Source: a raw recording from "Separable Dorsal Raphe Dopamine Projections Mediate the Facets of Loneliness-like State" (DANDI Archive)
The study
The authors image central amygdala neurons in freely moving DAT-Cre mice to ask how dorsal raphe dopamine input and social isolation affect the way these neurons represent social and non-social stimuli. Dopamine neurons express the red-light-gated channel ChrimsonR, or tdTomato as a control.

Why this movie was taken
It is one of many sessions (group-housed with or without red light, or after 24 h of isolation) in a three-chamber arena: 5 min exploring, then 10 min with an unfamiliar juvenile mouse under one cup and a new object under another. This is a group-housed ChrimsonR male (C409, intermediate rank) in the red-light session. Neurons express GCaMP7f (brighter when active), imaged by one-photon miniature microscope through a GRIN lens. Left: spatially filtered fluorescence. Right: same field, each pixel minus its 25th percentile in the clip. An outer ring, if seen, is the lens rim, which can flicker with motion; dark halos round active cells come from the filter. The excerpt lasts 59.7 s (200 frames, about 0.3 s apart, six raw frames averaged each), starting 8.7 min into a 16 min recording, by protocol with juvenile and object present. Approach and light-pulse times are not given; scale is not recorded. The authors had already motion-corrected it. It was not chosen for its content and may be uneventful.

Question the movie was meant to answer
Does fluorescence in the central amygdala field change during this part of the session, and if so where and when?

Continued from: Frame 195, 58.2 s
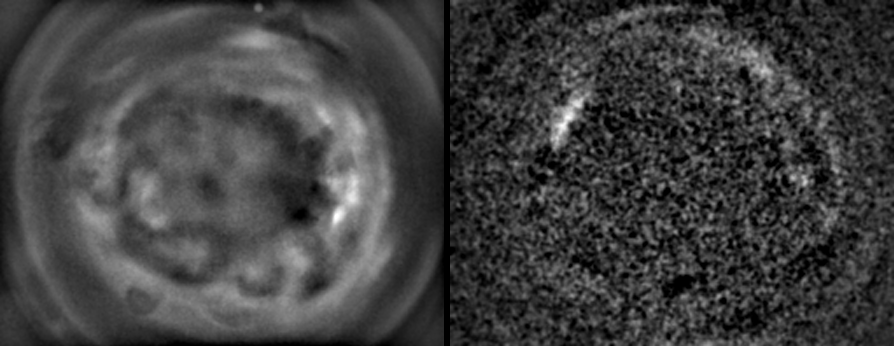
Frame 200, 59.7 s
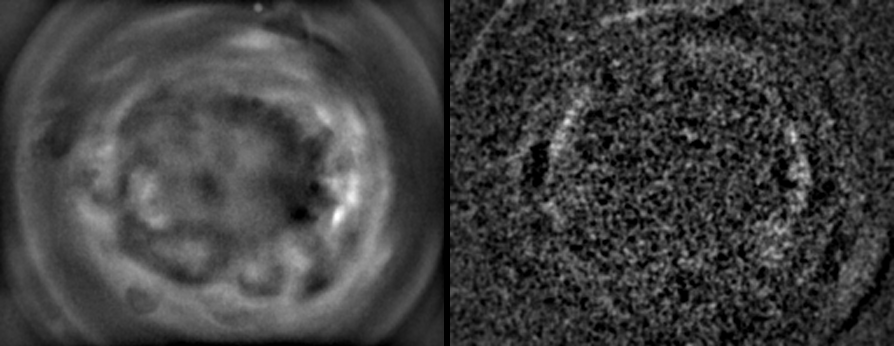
The amygdala population ends the excerpt near baseline, and tissue displacement or defocus probably causes most of the change. Beside the brightest lateral tissue, the compact GCaMP7f spot is lost by 58.5 s; a thin line appears by 58.8 s and thickens into a dark-flanked arc by 59.7 s. The opposite-margin streak weakens and lengthens, and bands appear near the lens rim from 59.4 s, beyond any imaged neurons. A soft lower-lateral patch at 59.7 s could be weak firing, but it arises amid this movement.

The lower-margin site shows no new bout. It stays within its ordinary fluctuation just below its reference from 58.5 to 59.7 s, so the dark spot that seems to come and go carries little meaning. Across the minute, this site gives the largest local change, but its slow climbs and abrupt loss are not the shape of a typical calcium transient, so firing there is probable at best. The site beside the brightest lateral tissue, near 18.6 and 39.6 s, has the more typical quick rise and slower fall. There is no population-wide recruitment, and no link to dopamine or the juvenile can be drawn.

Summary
Central amygdala neurons are mostly GABAergic (PMC9300707), some groups inhibit one another (PMC8260764), and they project to brainstem and hypothalamic targets. Spiking admits calcium, which brightens GCaMP7f until it is cleared. For most of this minute the visible field stayed near baseline, and the central tissue never rose. The largest local change was a compact, cell-sized site at the lower margin. It was raised briefly at 3.6 s, peaked at 7.5, 15.0 and 19.8 s, was weak for about 12 s, climbed from 33.9 s to its maximum at 39.3 to 40.2 s, and declined slowly to about half by 47.4 s. By 48.0 s it had fallen below its reference; it was darkest at 49.2 s, recovered, dipped again near 54.6 s and ended close to the reference. Sideways tissue motion accounts for almost none of this. Yet slow climbs and an abrupt loss are the reverse of the quick rise and slow fall seen in clear cells elsewhere in this dataset, so neuronal firing is probable rather than shown. A lateral site near 18.6 and 39.6 s, and a patch on the opposite margin from about 40 to 47 s, have more typical courses. Long arcs and paired bright and dark edges, prominent at 22.5 to 31.5 s and after 58 s, mostly fit displacement or defocus.

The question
Partly answered. Fluorescence does change, locally and intermittently. At the lower margin it is raised around 5 to 11, 13 to 21 and 34 to 47.5 s, and lost by 48.0 s; at 43.5 s the compact spot is visible, while at 33.6 s it is at most very faint. Beside the brightest lateral tissue it rises at 18.3 to 19.8 s and 39 to 42 s, when the lower-margin site is also high. Other changes along the margins (0.0, 27.0, 45.6 and 59.7 s) are real but ambiguous, because many follow edges or extend beyond the cells. Central tissue shows no clear change. The movie cannot say whether dopamine input, the juvenile or the object caused any of this, since light-pulse and approach times are missing.

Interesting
1. The lower-margin site holds a raised state for about 13 s and then loses it within 0.6 s, falling well below its earlier quiet level. A tonically active cell that is suddenly inhibited might do this. A local focus change, or blood in a small vessel, could too. I am confident of the change, not of its source. A similar lower-margin site in this mouse's recording after isolation also fluctuates without typical transients. Test: image a calcium-independent fluorophore in the same field, which separates motion from calcium (PMC9518861), and label vessels.

2. The lower-margin, lateral and opposite-margin sites tend to rise together, most clearly near 40 s. Shared input could recruit them; in slices, dorsal raphe dopamine terminals evoked fast glutamate currents in most central amygdala neurons tested (PMC4752823). Confidence is low, because a common focus change could also link them. Test: align the sites to light pulses and behaviour, and repeat in no-opsin controls.

3. Activity appears sparse and confined to the margin, whereas a no-opsin control animal showed many active cells nearer the centre of its field. Mutual inhibition might limit co-activity, but cells in the centre here may be unlabelled or out of focus. Test: check expression and focus histologically, then silence local interneurons while imaging.

